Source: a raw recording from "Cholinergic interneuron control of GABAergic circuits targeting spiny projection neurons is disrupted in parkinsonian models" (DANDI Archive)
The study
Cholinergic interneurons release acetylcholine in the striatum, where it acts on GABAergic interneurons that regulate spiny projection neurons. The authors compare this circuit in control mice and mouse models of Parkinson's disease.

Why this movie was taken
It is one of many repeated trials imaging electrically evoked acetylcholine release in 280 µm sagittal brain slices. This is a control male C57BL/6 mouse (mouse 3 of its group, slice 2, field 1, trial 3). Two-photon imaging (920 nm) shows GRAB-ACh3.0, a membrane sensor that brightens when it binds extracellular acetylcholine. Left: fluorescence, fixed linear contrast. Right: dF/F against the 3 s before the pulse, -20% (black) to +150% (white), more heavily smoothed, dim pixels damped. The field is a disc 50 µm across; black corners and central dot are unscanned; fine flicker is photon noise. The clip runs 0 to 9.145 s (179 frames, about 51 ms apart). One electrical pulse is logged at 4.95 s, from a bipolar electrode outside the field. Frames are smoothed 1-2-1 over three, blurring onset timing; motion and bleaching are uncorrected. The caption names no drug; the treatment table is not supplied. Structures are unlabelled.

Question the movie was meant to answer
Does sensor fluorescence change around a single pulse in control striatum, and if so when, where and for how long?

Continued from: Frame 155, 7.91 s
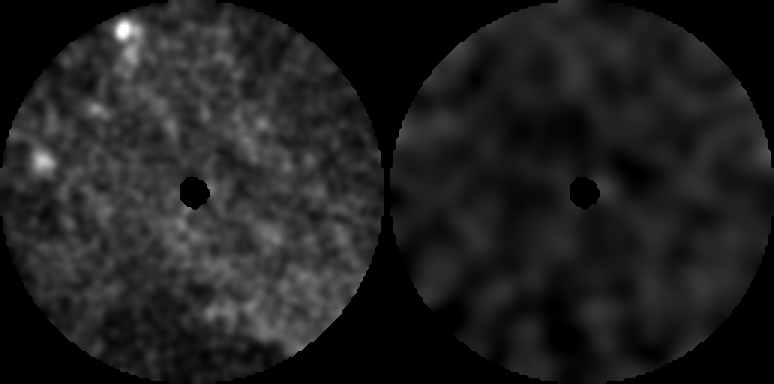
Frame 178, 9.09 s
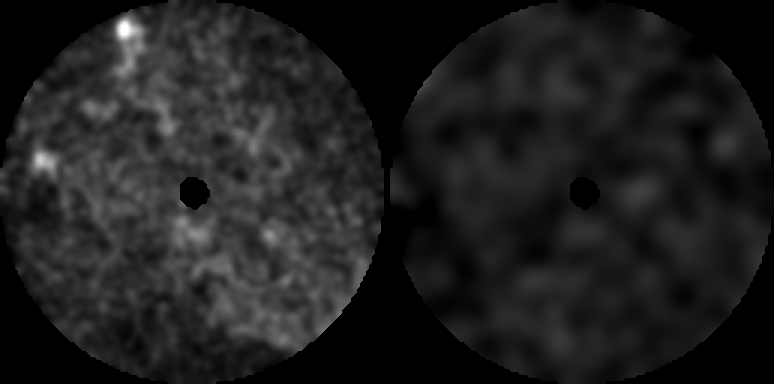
Acetylcholine signalling stays at rest to the end of the recording, about 4.1 s after the pulse. Interior GRAB-ACh3.0 dF/F remains near zero, with no broad late release, rebound or dip. Two small spots at 8.89 s, one below the lower bright spot and one beside the centre, do not hold their places at 9.09 s. The first lies where a similar spot flashed at 6.52 s. Repeated local release there is possible, but the tissue is dim and each flash vanished faster than the evoked signal decayed, so noise remains likelier.

In this trial, then, one pulse gave one main transient: a near-synchronous rise across almost all the neuropil within about a frame, a peak near 110%, a decay near 0.2 s down to about 15%, a small shoulder near 8% until about 6.06 s, and recovery by about 1.4 s after the pulse. Axonal release followed by cholinesterase clearance probably explains the main transient, but neither the route of axon activation nor the effect on GABAergic interneurons is visible.

At 8.89 and 9.09 s, the upper bright spot's extension again nearly meets the labelled segment, favouring one neurite.

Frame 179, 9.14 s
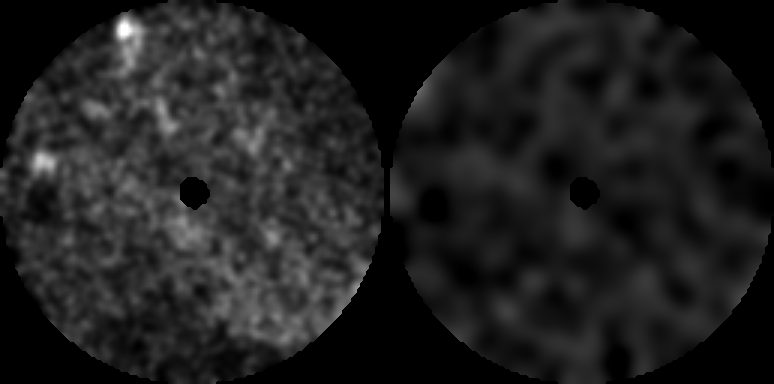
The striatal patch ends the recording at rest, with no new acetylcholine release or broad dip in this last 50 ms. Interior GRAB-ACh3.0 dF/F still averages near zero. The faint patch beside the unscanned centre at 9.09 s is gone one frame later, faster than the evoked signal decayed, so noise explains it better than release. Several small dark patches appear, including one in the dim tissue below the lower bright spot, but they are scattered, whereas an interneuron pause should lower acetylcholine broadly. The last frame has no later neighbour to be averaged with, which probably makes its flicker stronger.

Both bright spots and the labelled segment keep their places, so tissue movement is not masking a change. The gap between the upper spot's extension and the segment remains, leaving a single neurite likely but unproven. The quiet ending leaves the earlier reading unchanged: one brief evoked transient, then recovery.

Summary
In striatum, cholinergic interneuron axons release acetylcholine, cholinesterase destroys it, and GRAB-ACh3.0 reports what reaches labelled membranes. From 0 to 4.83 s the neuropil stayed at rest, apart from an initial 4-5% elevation that sank as in other control recordings, probably early bleaching. Around the 4.95 s pulse, acetylcholine rose almost everywhere within about one frame. Interior dF/F was near 25% at 4.88 s, where smoothing probably carried the rise backward, then 83% at 4.93 s and 112% at 4.98 s. The rim followed one frame later, peaking near 97% at 5.03 s, probably because of scan order rather than diffusion; two other control fields show the same concentric offset. A near-synchronous axonal volley best explains so broad a rise.

The signal then fell everywhere, to about 59% at 5.14 s, 30% at 5.29 s and 18% at 5.39 s, fitting a time constant near 0.22 s. Cholinesterase clearance and sensor unbinding probably both shaped this fall. It then slowed, holding near 8-9% across the field from 5.65 to 6.06 s, and reached baseline by about 6.4 s. It stayed there until 9.14 s, with no rebound or broad dip.

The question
Yes. One pulse was accompanied by one large, brief rise in sensor fluorescence. Frames from 4.88 to 5.03 s show the rise, 5.09 to 5.55 s most of the decay, 5.65 to 6.06 s a small shoulder, and 6.4 to 9.14 s the recovered state. The signal peaked within about 0.1 s, halved in about 0.17 s and was at baseline about 1.4 s after the pulse. It filled nearly the whole field, including the dim lower region, which reached about 70% despite damping; the two bright spots responded weakly. The movie answers clearly whether and how long, and partly when and where: smoothing and scan order blur onset, and release sites are unresolved. It is one trial, and the cholinergic source is inferred.

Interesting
1. Both bright spots rose only about 20-35% at the peak while surrounding neuropil rose about 70-105%, although the labelled segment near the upper spot rose fully. Their extra glow did not scale with acetylcholine, so they may hold internal sensor or autofluorescent material. Weak relative response: fairly sure; cause: unsure, and the upper spot is clipped in the fluorescence display. Saturating acetylcholine, an emission spectrum and unlabelled slices would help separate these.

2. The main decay looked like one exponential near 0.2 s across the interior, suggesting clearance throughout the neuropil, and then left an 8% shoulder for about 0.4 s. In other striatal slices, a cholinesterase-inhibiting drug prolonged single-pulse GRAB-ACh3.0 signals (PMC13449880), so clearance probably matters here. I am fairly sure of both phases, but not whether the shoulder is continuing release, slow clearance or a small optical change; another control field from this slice lacks it. Repeating the trial, and blocking later firing or inhibiting cholinesterase partially, would help.

3. No broad dip followed the transient, although interneurons often pause after synchronous excitation in other striatal work (PMC12187130). Either no pause occurred, the shoulder covered it, or resting acetylcholine barely engages the sensor. I am fairly sure there was no large dip, but unsure why. Recording interneuron firing alongside the sensor, and adding a muscarinic antagonist that blocks the sensor to reveal resting signal, would test this.

